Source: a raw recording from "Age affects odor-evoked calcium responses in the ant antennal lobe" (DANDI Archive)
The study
The authors image odour-evoked calcium signals in the antennal lobe of living clonal raider ants (Ooceraea biroi), comparing workers about two weeks old (nurse-like) with workers about two months old (forager-like). Ants received five general odorants or two alarm pheromones, at 3% or 48% in paraffin oil, or the oil alone.

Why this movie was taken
It is one trial of many, not chosen for what it shows: a 61-day-old worker given 3% ethanol, a general odorant, triggered from 2.4 to 7.4 s. The same ant has other trials, including another with 3% ethanol and an oil control. GCaMP6s (brighter when calcium rises) is expressed in Orco-positive olfactory sensory neurons, whose axons end in the glomeruli. Two-photon imaging of the right lobe; up is lateral, right is anterior. Top row: mean of 4 planes 25-70 µm deep; bottom: mean of 4 planes 85-130 µm deep; glomeruli elsewhere are missed. Left: fluorescence, with contrast set per row. Right: change from the first 3 volumes (dark grey none, brighter a rise, black a fall). 40 volumes, 1.21 s apart, 0-47.18 s; 0.385 µm per pixel. Planes are aligned in x and y only; depth shifts can cause flicker or mottling, and bleaching is uncorrected.

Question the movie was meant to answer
Does calcium in the sensory axons change around the ethanol stimulus, and if so where, when and for how long?

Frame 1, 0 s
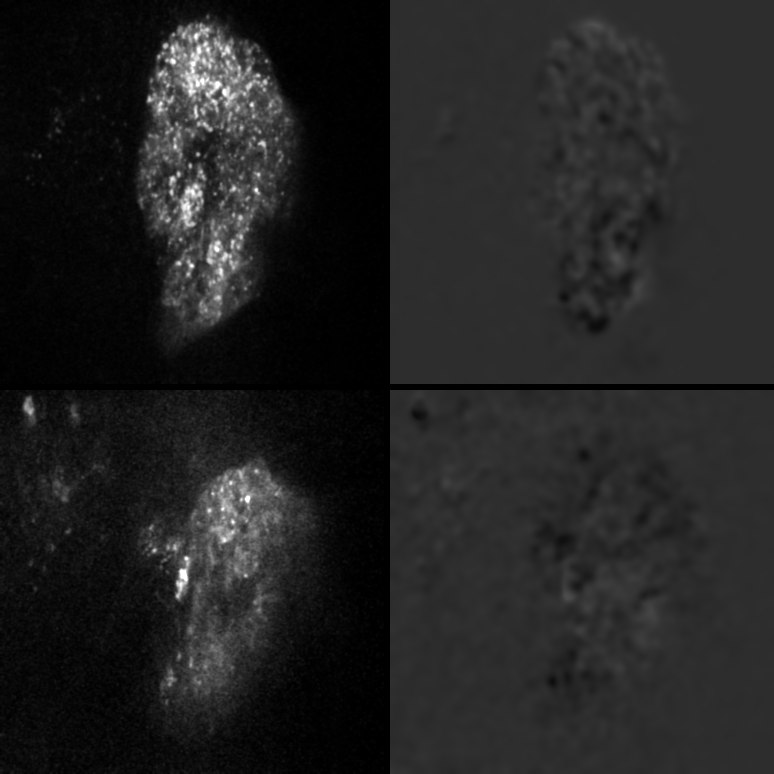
The antennal lobe is the ant's first olfactory relay. Sensory neurons in the antenna carry odorant receptors paired with Orco, which together form odour-gated cation channels. When an odour opens them, spikes travel to the axon terminals, where calcium enters and drives transmitter release onto projection and local neurons. Neurons sharing a receptor generally converge on one glomerulus, and clonal raider ants have around 500, so an odour is normally encoded by which glomeruli are activated. GCaMP6s here reports the sensory input alone, not the lobe's output. The experiment asks whether dilute ethanol recruits any of these inputs in an older, forager-like worker.

The axons are now at rest, 2.4 s before the odour. Their terminals fill the superficial lobe as dense, punctate neuropil around a darker centre that is probably poor in labelled endings. The deeper lobe is dimmer, partly because light scatters at depth, with faint streaks that may be axon bundles. This glow is resting GCaMP6s signal, reflecting indicator amount as well as calcium, so brighter patches need not be more active. The change maps show only fine mottling, with no glomerulus-sized rise; because this volume belongs to the baseline, near-zero change is expected, and the mottling gauges noise and slight movement.

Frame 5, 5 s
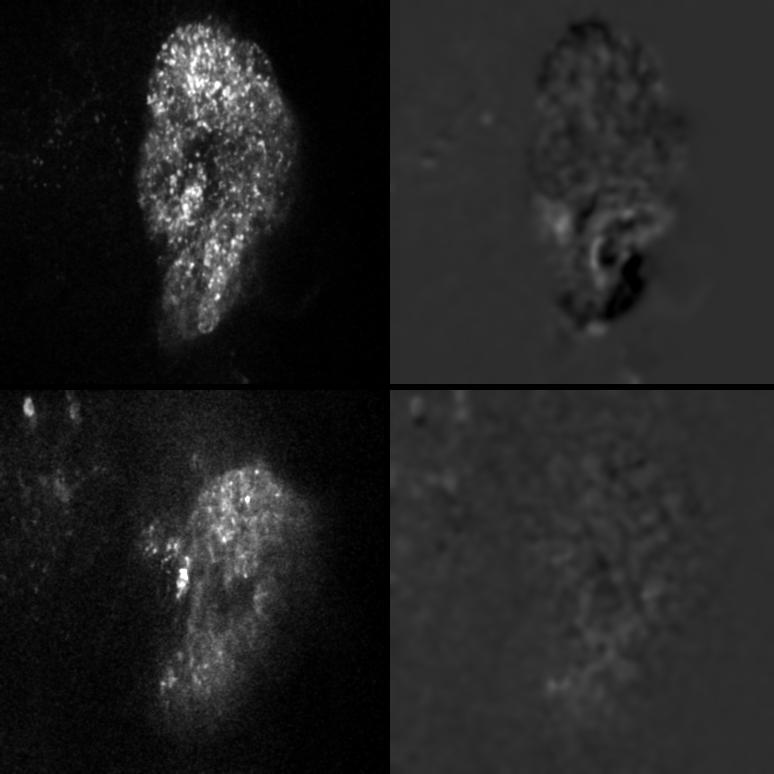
The ethanol has been switched on for about 2.4 s, and the sensory axons show one possible response. A patch about 12 µm across on the posterior side of the superficial lobe, roughly glomerulus-sized, has brightened by about a quarter, after only 7% in the volume before. Its bright terminals keep their arrangement while gaining signal, as calcium entry would produce. However, it lies level with a strong deformation, so movement could also explain it.

That deformation is at the medial end of the superficial lobe. Its anterior margin loses labelled neuropil along a sharp edge, and the part that remains looks narrower, with arcs of paired rise and fall just lateral to it. Odour-driven inhibition would more likely dim whole glomeruli while leaving their outline visible. Here the border itself disappears, so the tissue has probably tilted out of the imaged planes, or something has slid over it. Muscle contraction or haemolymph pulsation could do either. Timing supports movement: the same margin brightened at 1.2 s and was already darkening at 2.4 s, too early for odour to explain. The deeper lobe stays near baseline, apart from a weak medial rise.

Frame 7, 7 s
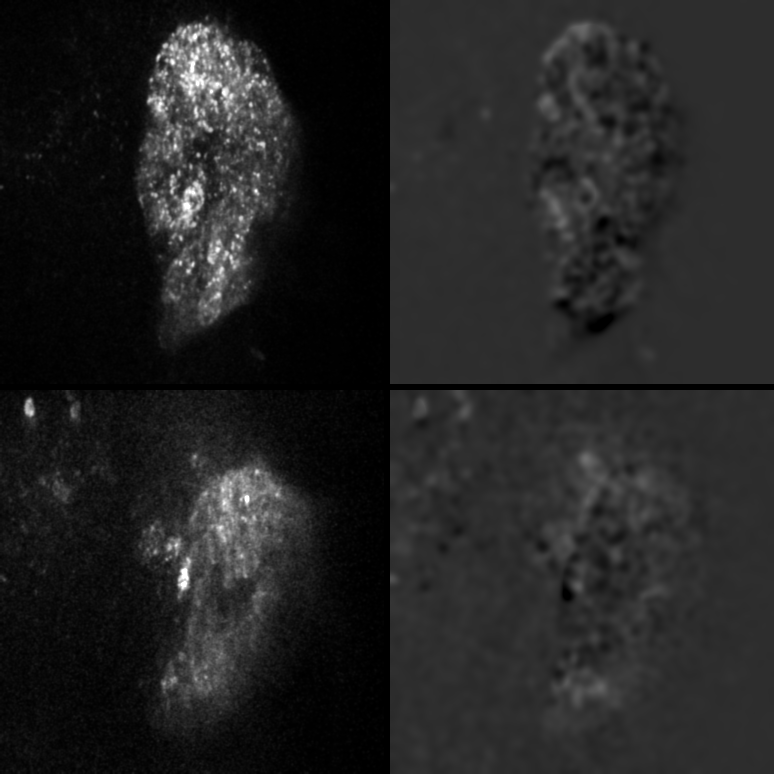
The lobe is still moving as the ethanol pulse nears its end, and its sensory axons show no unambiguous odour response. At the medial end, the arcs are gone by 6 s and labelled neuropil has returned along much of the anterior margin, leaving the loss concentrated at the tip. Such rapid recovery of an outline fits tissue swinging back into the imaged planes better than relief from inhibition.

By 7 s the disturbance has spread through both depths as coarse, interleaved rises and falls. A bright cluster in the posterior superficial lobe now looks ring-like, as if the planes cut its glomerulus at a different level, so the whole lobe has probably shifted in depth.

The posterior rise outlasts the arcs, which slightly favours real calcium entry. However, it weakens at 6 s, then stretches along the margin beside a new fall, so movement could still explain it. A faint medial rise in the deeper lobe is equally uncertain.

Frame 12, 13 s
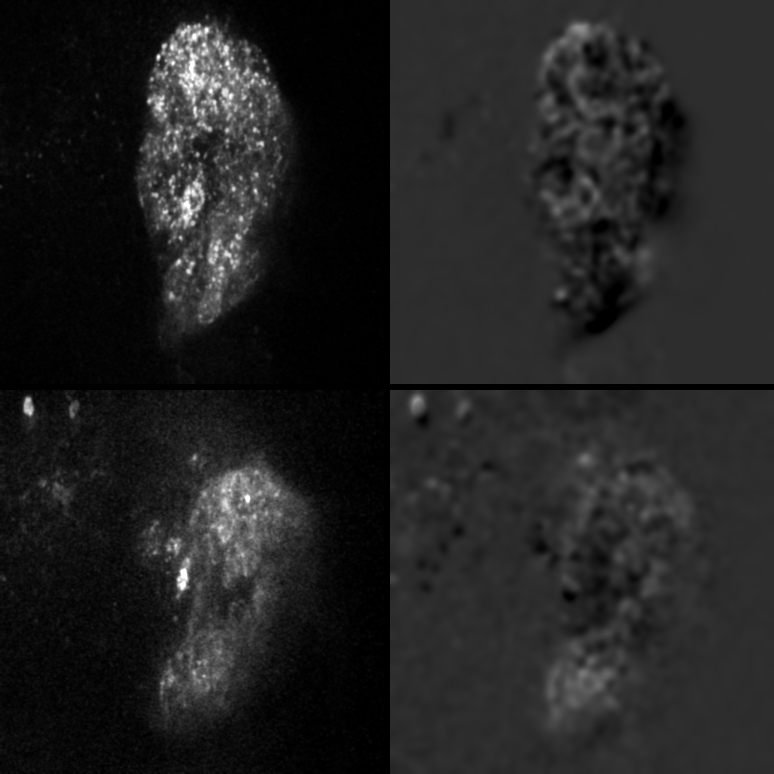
The superficial lobe now mostly holds the displaced position it took at about 7 s, and its sensory axons show no lasting ethanol response. The posterior superficial rise stays 10–16% above baseline until about 11 s, then falls to within about 6% by 12–13 s. The ring-and-hollow pattern around the neighbouring bright cluster strengthens over the same volumes. The two changes therefore part company: the ring fits a shift in depth, while the patch could be a brief calcium response outlasting the pulse by some 3–4 s, though movement beside it keeps this unproven.

The deeper lobe brightens laterally by about 8–10%, and its medial rise persists at 8 s, nearly vanishes at 10 s, then is strongest at 13 s, almost 6 s after odour offset. A lingering response should fade instead, although a delayed off-response cannot be excluded. In the last two volumes the superficial lobe loses labelled neuropil along its anterior margin and medial tip. Opposite changes at the two depths suggest the medial lobe has sunk: superficial planes then cut nearer its tapering surface, while deeper planes gain brighter neuropil from above. The bright bodies lateral and posterior to the lobe also brighten, one with an adjoining fall, as displacement would produce. Muscle activity probably drives these shifts, but no muscle is visible.

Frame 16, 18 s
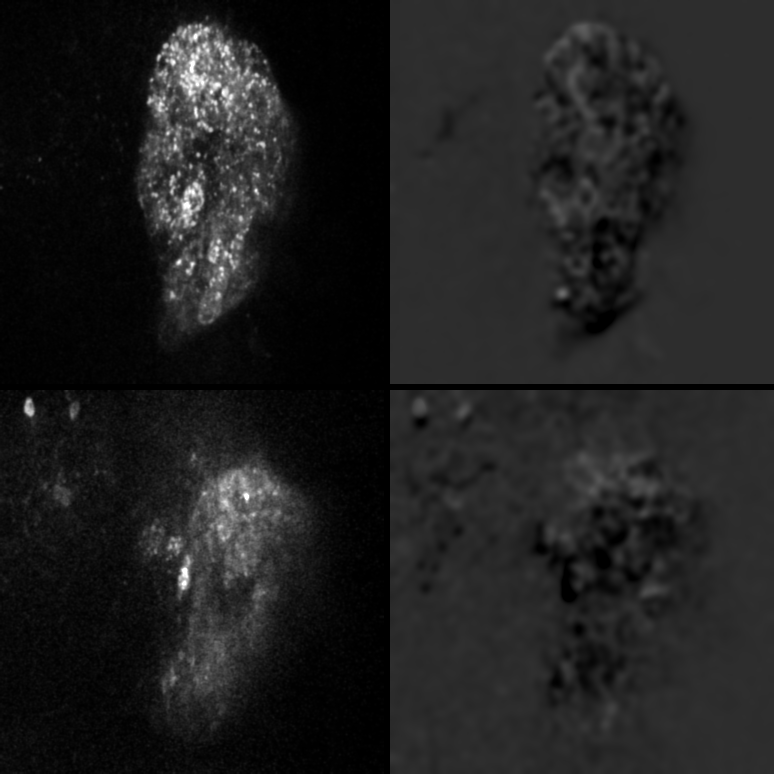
The lobe is partly settling back while its deeper planes continue to shift, and the sensory axons still show no clear ethanol response. The deeper medial rise weakens from 15 s and gives way to patchy falls by 18 s. Along the superficial anterior margin, the loss of labelled neuropil stays strong until about 16 s, then eases, although the medial tip remains depleted. Both changes reverse, as expected if the medial lobe had sunk, but the deeper one starts first, so simple sinking is too neat. The lobe probably tilts or deforms unevenly.

The bright bodies outside the lobe show the movement best: at 17 s their rises become paired falls and rises, then revert one volume later, which fits a brief displacement rather than calcium entry. At 18 s, falls deepen in the central deeper lobe and in the bright structure on its posterior edge. That shared change favours movement, perhaps with some bleaching, over odour-driven inhibition, more than 10 s after odour offset.

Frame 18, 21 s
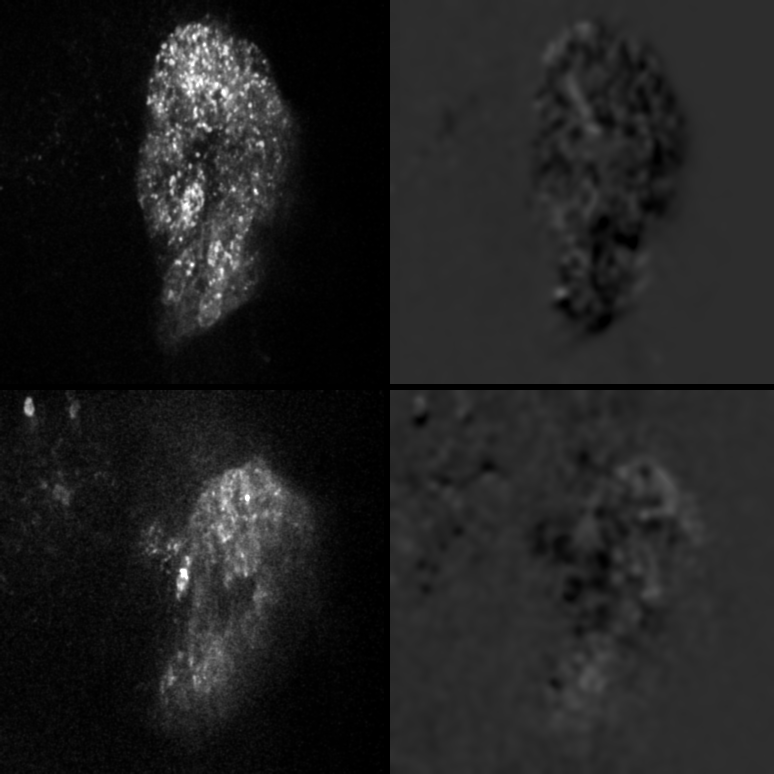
The lobe continues to rock rather than settle, and its sensory axons show no convincing ethanol response more than 13 s after odour offset. The bright bodies outside the lobe again become paired falls and rises at 19 s and largely revert by 21 s, marking another brief displacement.

Afterwards the deeper lobe gains signal along its anterolateral margin and, weakly, at its medial end, while the superficial lobe remains depleted along its anterior side and medial tip. These opposite changes again suggest that tissue has moved down, probably by an uneven tilt. The medial rise has now come and gone several times without further odour, which further weakens the off-response idea.

The fall in the bright structure on the posterior edge eases by 21 s; bleaching would not recover this way, so movement explains it better. A narrow streak of increased signal persists in the lateral superficial lobe, but it looks more like a shifted boundary or axon bundle than an activated glomerulus.

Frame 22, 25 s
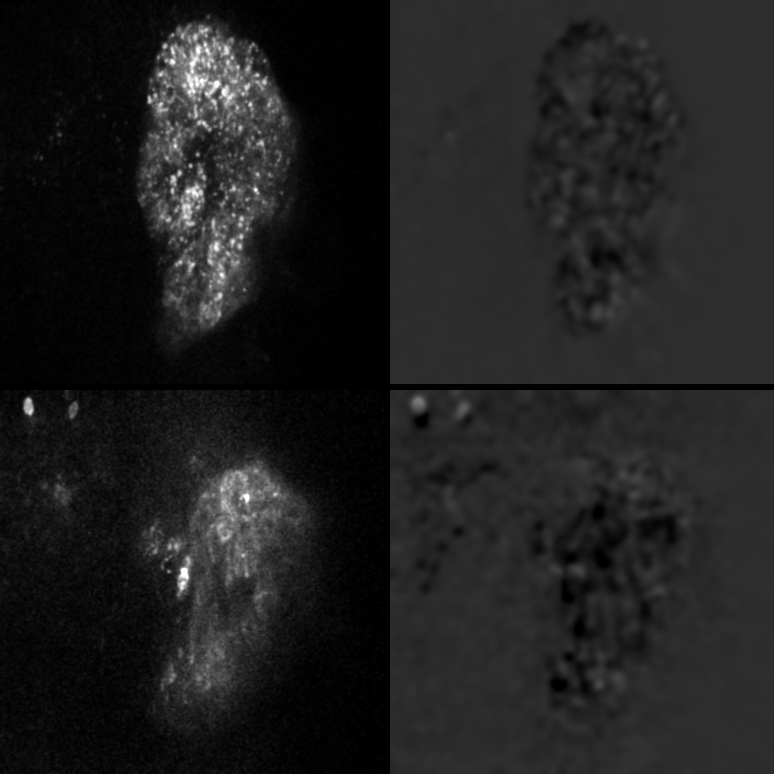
The lobe swings back and forth between two positions, and the superficial and deeper planes now alternate so closely that movement explains most of the change. At 23 s the superficial anterior margin and medial tip largely recover while the deeper medial rise nearly vanishes. At 24 s the superficial loss and the deeper medial and anterolateral rises return together, and by 25 s both reverse again. Repeated sinking and rising, probably with some tilt, fits this better than calcium entry; muscle or haemolymph pumping could drive it, though sampling every 1.2 s may miss faster motion.

The lateral streak also fades at 23 s, returns at 24 s and is gone at 25 s, so it is probably a shifted boundary. When the superficial lobe is nearest its baseline outline, no glomerulus-sized rise remains, arguing against a prolonged ethanol response there. Central and posterior deeper falls strengthen at 25 s, perhaps because the lobe overshoots its starting position, with bleaching possibly contributing.

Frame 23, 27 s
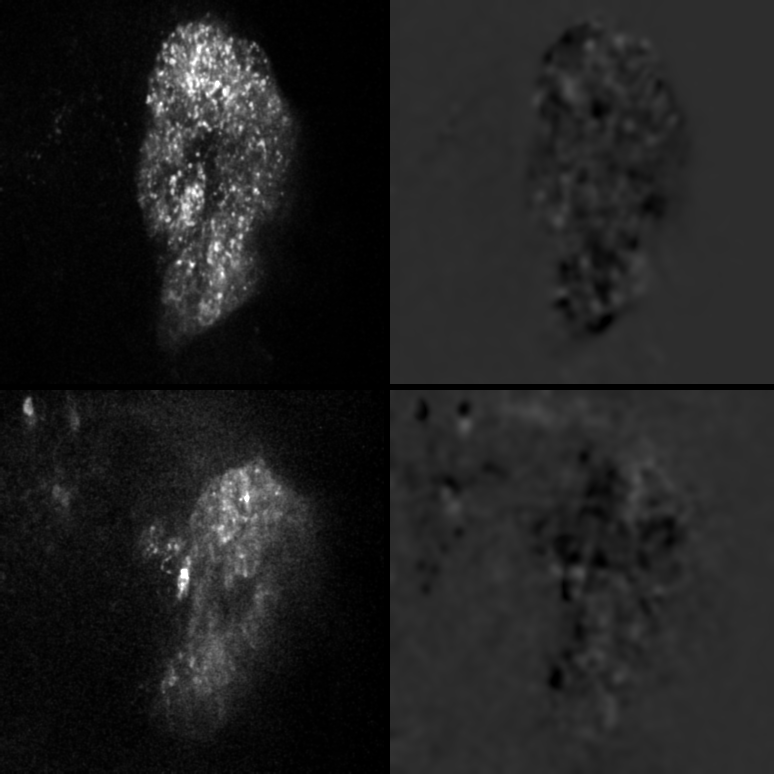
The lobe rocks again and its sensory axons still show no identifiable ethanol response, 19 s after odour offset. The bright bodies lateral and posterior to the lobe give the clearest evidence. At 25 s they show rises with falls on their medial side; by 27 s one shows only a fall and the other a fall with a rise medial to it. Both now look dimmer and drawn out medially, so they have probably swung from a lateral to a medial offset, perhaps moving while the planes were being scanned. A calcium change would alter their brightness without reversing this pairing.

The superficial medial tip loses signal again along its anterior edge as falls in the deeper medial lobe partly ease, repeating the earlier opposition between depths. Falls in the central and anterolateral deeper lobe remain through this swing. Such persistence suggests a slower component, probably lasting displacement or bleaching; these frames cannot separate them, and delayed inhibition seems less likely.

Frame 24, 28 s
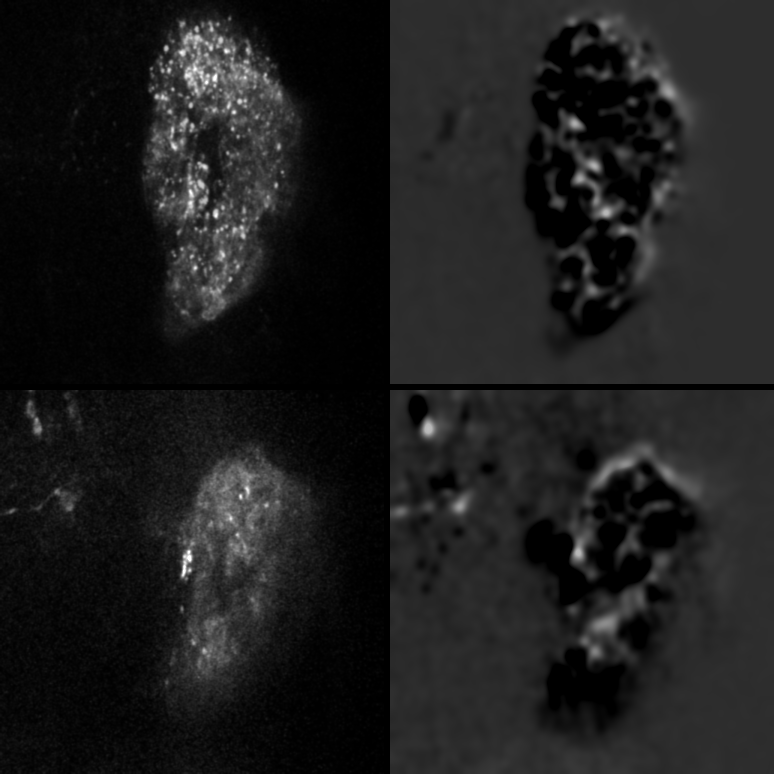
The whole lobe has lurched within a single 1.2 s volume, by far the largest movement so far, about 20 s after the ethanol ended. In the superficial planes, the posterior margin gives way to falls while a rim of rise appears along the anterior margin. In the deeper planes, the lateral border gains a bright rim and the medial end darkens. Even after alignment the lobe remains displaced laterally, by about 2.5 µm superficially and 4 µm deeper, and slightly anteriorly, so its depths have sheared. The bright bodies outside it appear to move the opposite way, medially.

It has also moved in depth. The punctate cluster behind the deeper lobe nearly vanishes, while a thin process comes into view, running to a third, dimmer body medial to the two bright ones; it is probably a neurite or fine trachea. The larger dark core and dimmer, smoother neuropil suggest that the planes now cut deeper tissue, as if the brain had risen, the reverse of the earlier sinking. A strong muscle contraction is the likeliest cause, though unseen. Any calcium change in the axons would now be masked, so these widespread falls should not be read as inhibition.

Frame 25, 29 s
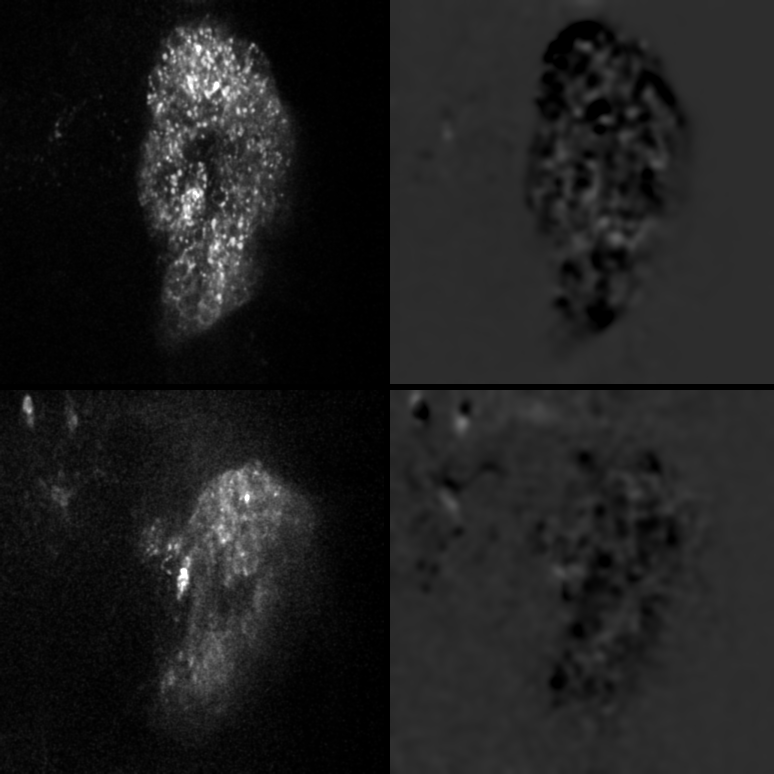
The lobe has sprung back most of the way within one 1.2 s volume, so the lurch was a brief, elastic displacement rather than a lasting change in its sensory axons. In the deeper planes the punctate cluster behind the lobe reappears, the thin process leaves view, and the lateral rim and dense falls give way to weak mottling. Calcium dynamics could not remove and restore whole structures this way; a muscle contracting and relaxing probably could.

The return is incomplete. Superficial neuropil is still depleted at the lateral end, along the anterolateral margin and at the medial tip, with no matching outer rim of rise, so those edges have probably left the planes. The two bright bodies outside the lobe show oppositely ordered rise–fall pairs, suggesting uneven deformation.

The deeper lobe is still about 9% below its start, much as before the lurch, and the dim tissue behind it has faded by a similar fraction. A slow loss common to both fits bleaching or lasting displacement better than inhibition of the axons. No glomerulus-sized rise emerges, 22 s after odour offset.

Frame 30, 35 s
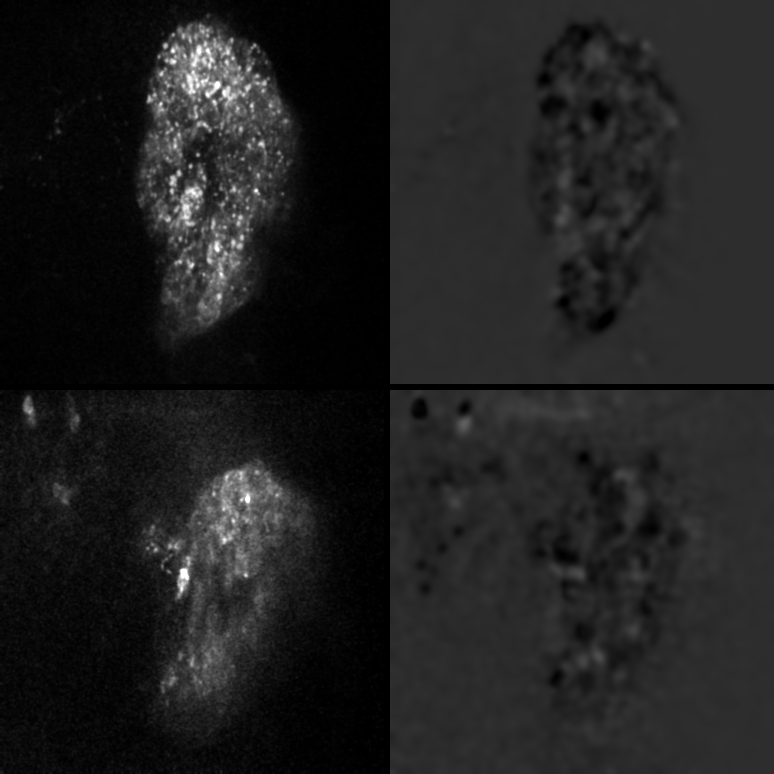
The superficial lobe see-saws with shrinking amplitude after the lurch, and its sensory axons still show no convincing ethanol response up to 28 s after offset. At 30 s the lateral end nearly recovers while falls deepen in the medial lobe; at 31 s the lateral falls return and the medial tip shows a weak rise. Opposite changes at the two ends fit a tilting lobe. By 34–35 s, most of these changes are milder, though the tip still alternates.

At 34 s a rounded, roughly glomerulus-sized rise appears at the medial tip, but it becomes a fall one volume later at that moving edge, so displacement explains it better than activation. Two compact falls persist in the lateral superficial lobe from 31 s; lasting misalignment or bleaching seems likelier than inhibition this late.

Deeper falls strengthen at 30 s then partly ease, again favouring movement. The bright bodies keep nearly the same offset, so surrounding tissue probably has not fully returned to its starting position relative to the lobe.

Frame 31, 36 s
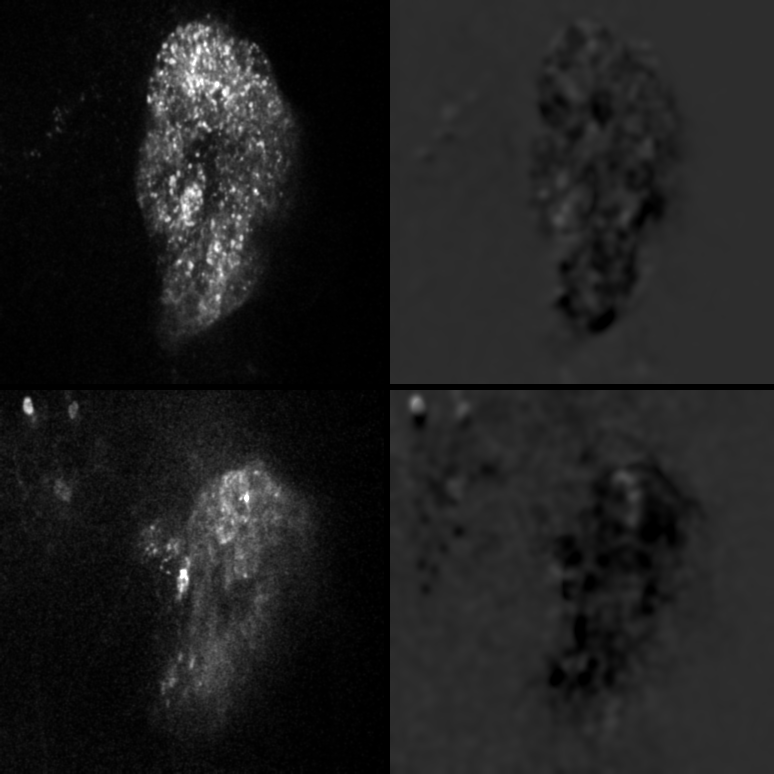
The lobe and its surroundings have jolted again, about 29 s after the ethanol ended, and the sensory axons still show no identifiable odour response. The two bright bodies outside the lobe, drawn out and offset medially at 35 s, are now compact, and each shows a rise with a fall on its medial side, so they have swung laterally relative to the lobe. Their earlier offset was therefore a temporary position rather than a lasting failure to return.

In the same volume the deeper lobe drops from about 7% to 14% below its start, most strongly anterolaterally and toward the medial end. Lateral bodies also accompanied deeper falls at 25 s, but at 12–16 s they accompanied deeper gains, so the bodies' position alone does not set the lobe's brightness; depth or tilt must differ too. Bleaching would not jump within 1.2 s, and delayed inhibition need not coincide with displaced bodies. A curved rise persists in the lateral deeper lobe, but beside strong falls it probably marks shifted neuropil. Superficially, lateral falls ease while the anterior margin loses signal, consistent with uneven tilting.

